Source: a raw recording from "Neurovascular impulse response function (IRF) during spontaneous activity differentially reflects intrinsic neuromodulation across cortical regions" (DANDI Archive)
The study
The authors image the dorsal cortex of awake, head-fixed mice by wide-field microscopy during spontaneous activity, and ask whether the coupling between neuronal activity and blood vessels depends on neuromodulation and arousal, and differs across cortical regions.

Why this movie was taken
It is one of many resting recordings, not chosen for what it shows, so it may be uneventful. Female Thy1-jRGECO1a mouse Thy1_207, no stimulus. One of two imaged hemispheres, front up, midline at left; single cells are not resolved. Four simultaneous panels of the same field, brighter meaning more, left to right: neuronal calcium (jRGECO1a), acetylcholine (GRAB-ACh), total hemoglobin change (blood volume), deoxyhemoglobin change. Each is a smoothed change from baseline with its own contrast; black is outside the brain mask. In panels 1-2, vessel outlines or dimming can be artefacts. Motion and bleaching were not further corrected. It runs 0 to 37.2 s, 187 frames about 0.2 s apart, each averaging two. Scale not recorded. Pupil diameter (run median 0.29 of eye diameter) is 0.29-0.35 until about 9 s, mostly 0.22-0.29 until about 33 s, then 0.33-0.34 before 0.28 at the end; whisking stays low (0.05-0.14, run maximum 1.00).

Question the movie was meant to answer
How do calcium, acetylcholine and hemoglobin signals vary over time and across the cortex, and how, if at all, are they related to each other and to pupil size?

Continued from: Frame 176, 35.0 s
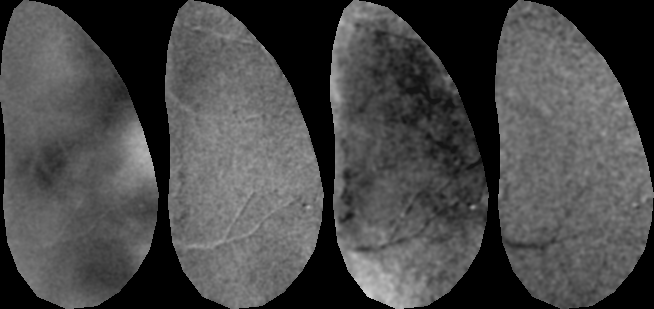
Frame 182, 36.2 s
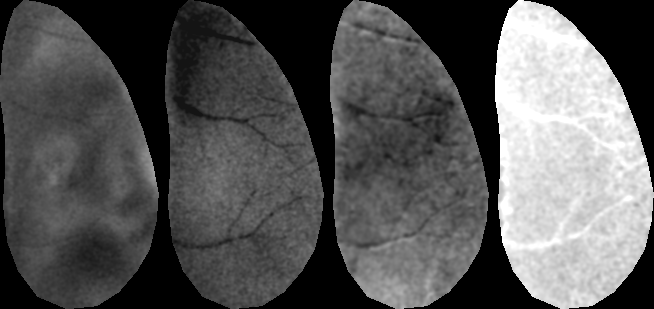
The vessels swing into strong undersupply, and oxygen-poor blood drains through all the large veins. Blood volume is lowest anterolaterally at 35.4-35.6 s and begins recovering by 36.2 s, while deoxyhemoglobin climbs throughout. The excess enters the anterior veins first by 35.4 s, then the posterior vein, whose lateral part shows it by 35.8 s and midline stem by 36.0 s, again fitting delayed drainage.

Anterolateral neurons are quiet or silent through much of this, deepest at 36.0 s, where volume is also lowest. That overlap suits local coupling, but volume was already low at 35.0 s, so silence need not be the cause. Posterior neurons fire at 35.2 and 35.6 s, and a fine posterior vessel, possibly an arteriole, fills by 35.8 s, although the surrounding tissue loses volume.

Anteromedial acetylcholine sinks steadily to a deep low, probably as release wanes. Darkening vessel lines show that deoxyhemoglobin absorption contributes. Silences deepen and lift within 0.2 s meanwhile, so low acetylcholine may permit them without setting their timing.

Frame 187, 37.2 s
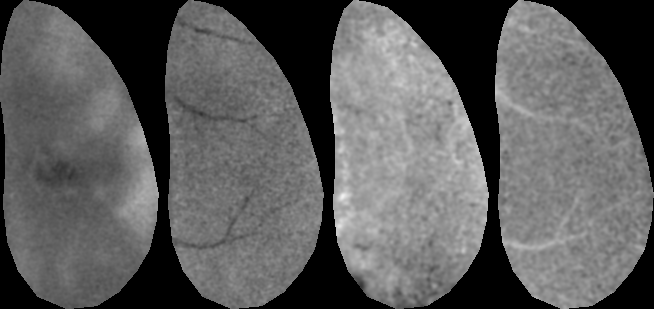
The vessels end the recording with another refill, while acetylcholine pulses and neuronal silence briefly gives way to a moving bout. Lateral-margin and posterior neurons fire at 36.4 s, posterior neurons again at 36.6 s, and medial parietal neurons flare at 36.8 s, then fall quiet as lateral cortex activates.

Anteromedial acetylcholine leaps from its low between 36.4 and 36.6 s, exceeds its surroundings by 36.8 s and is fading by 37.2 s. Release is likely, since blood volume rises there meanwhile. The flare follows this onset, again fitting acetylcholine at transitions, although the pupil is returning to a smaller size.

Blood volume gains first anteromedially, before the flare, and is high nearly everywhere by 37.2 s. Low anterolateral branches refill last, and the posterior margin stays low despite its firing, favouring a shared drive over local coupling here. The anterior vein's volume reversal at 36.4 s suggests movement. Deoxyhemoglobin falls throughout, with veins retaining slight excess as washout lags.

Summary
The dorsal cortex works as a neurovascular system. Neurons fire in shifting regional bouts, basal forebrain axons probably supply acetylcholine, and arterioles set inflow that later washes through the veins. Early on (0-6 s), blood volume swung almost as one sheet, cresting near 1.4-2.0 and 5.0-5.4 s, while calcium stayed patchy. Deoxyhemoglobin fell about 0.4 s after each gain in volume and rose after each loss. The large posterior vein trailed the tissue by about 0.4 s; the anterior vein usually turned first.

From 9 s, regional fillings sometimes followed local firing. The clearest came at 27.4-28.4 s, when anterior and anterolateral cortex filled about a second after its burst began while posterior and medial parietal volume stayed low. Acetylcholine pulsed throughout, strongest anteromedially: the larger pulses came near 1.2, 4.0-4.6, 6.2, 14.8-15.4, 18.6, 21.6, 28.6 and 32.2-34.0 s, with weaker ones near 7.8, 9.6, 11.6, 23.8, 25.8 and 36.8 s. Silences lifted with them, and most came with a medial parietal flare. By 37.2 s the vessels were refilling and the last pulse was fading.

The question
This movie answers it partly. Calcium varied fastest and most regionally, acetylcholine mainly in anteromedial pulses, and hemoglobin in broad seconds-long swings. With the shared swing removed, each region's volume still followed its own calcium after 0.4-1.2 s (correlations 0.3-0.6), so local coupling exists beneath a shared drive, a division described in mouse visual cortex (PMC4922613). Volume across the cortex rose by about 0.7 µM within 0.4-0.8 s of acetylcholine pulses, but calcium rose then too, so which signal drives it is unresolved. Pupil size and acetylcholine were moderately and positively related in 1.5 s averages (correlation 0.46), too few to be sure; volume was barely related to pupil (0.13). One hemisphere, low whisking and vessel movement prevent a test of whether arousal changes coupling.

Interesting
1. Twelve of 14 acetylcholine pulses came within 0.4 s after, or with, a medial parietal flare, against about a third expected by chance. The flaring patch is finely grained and could be trunk or hindlimb sensory cortex answering small movements, which are known to drive neural and vascular signals (PMC8802326). I am fairly sure of the pairing and unsure of the cause. Body filming and sensory mapping would test it.

2. Deep calcium silence covered about 18% of cortex when anteromedial acetylcholine was low and 1% when high, while strongly active area grew from 7 to 17%. Acetylcholine may limit silence rather than bursts. In a similar imaging system, 3-9% of the light in the acetylcholine channel was red indicator (PMC11177117), so its faint posterior echoes of calcium may be leakage. A mutant sensor and silencing of cholinergic axons would test both.

3. Some hemisphere-wide vascular swings recurred every two to four seconds, faster than typical vasomotion. Vessel-edge movement recurred at a similar pace and exaggerates single frames (6.0, 11.6, 23.8 s), but venous washout shows the swings are partly real. Noradrenergic or systemic drive could contribute. Motion correction with respiration, blood pressure and noradrenaline recordings would test this.

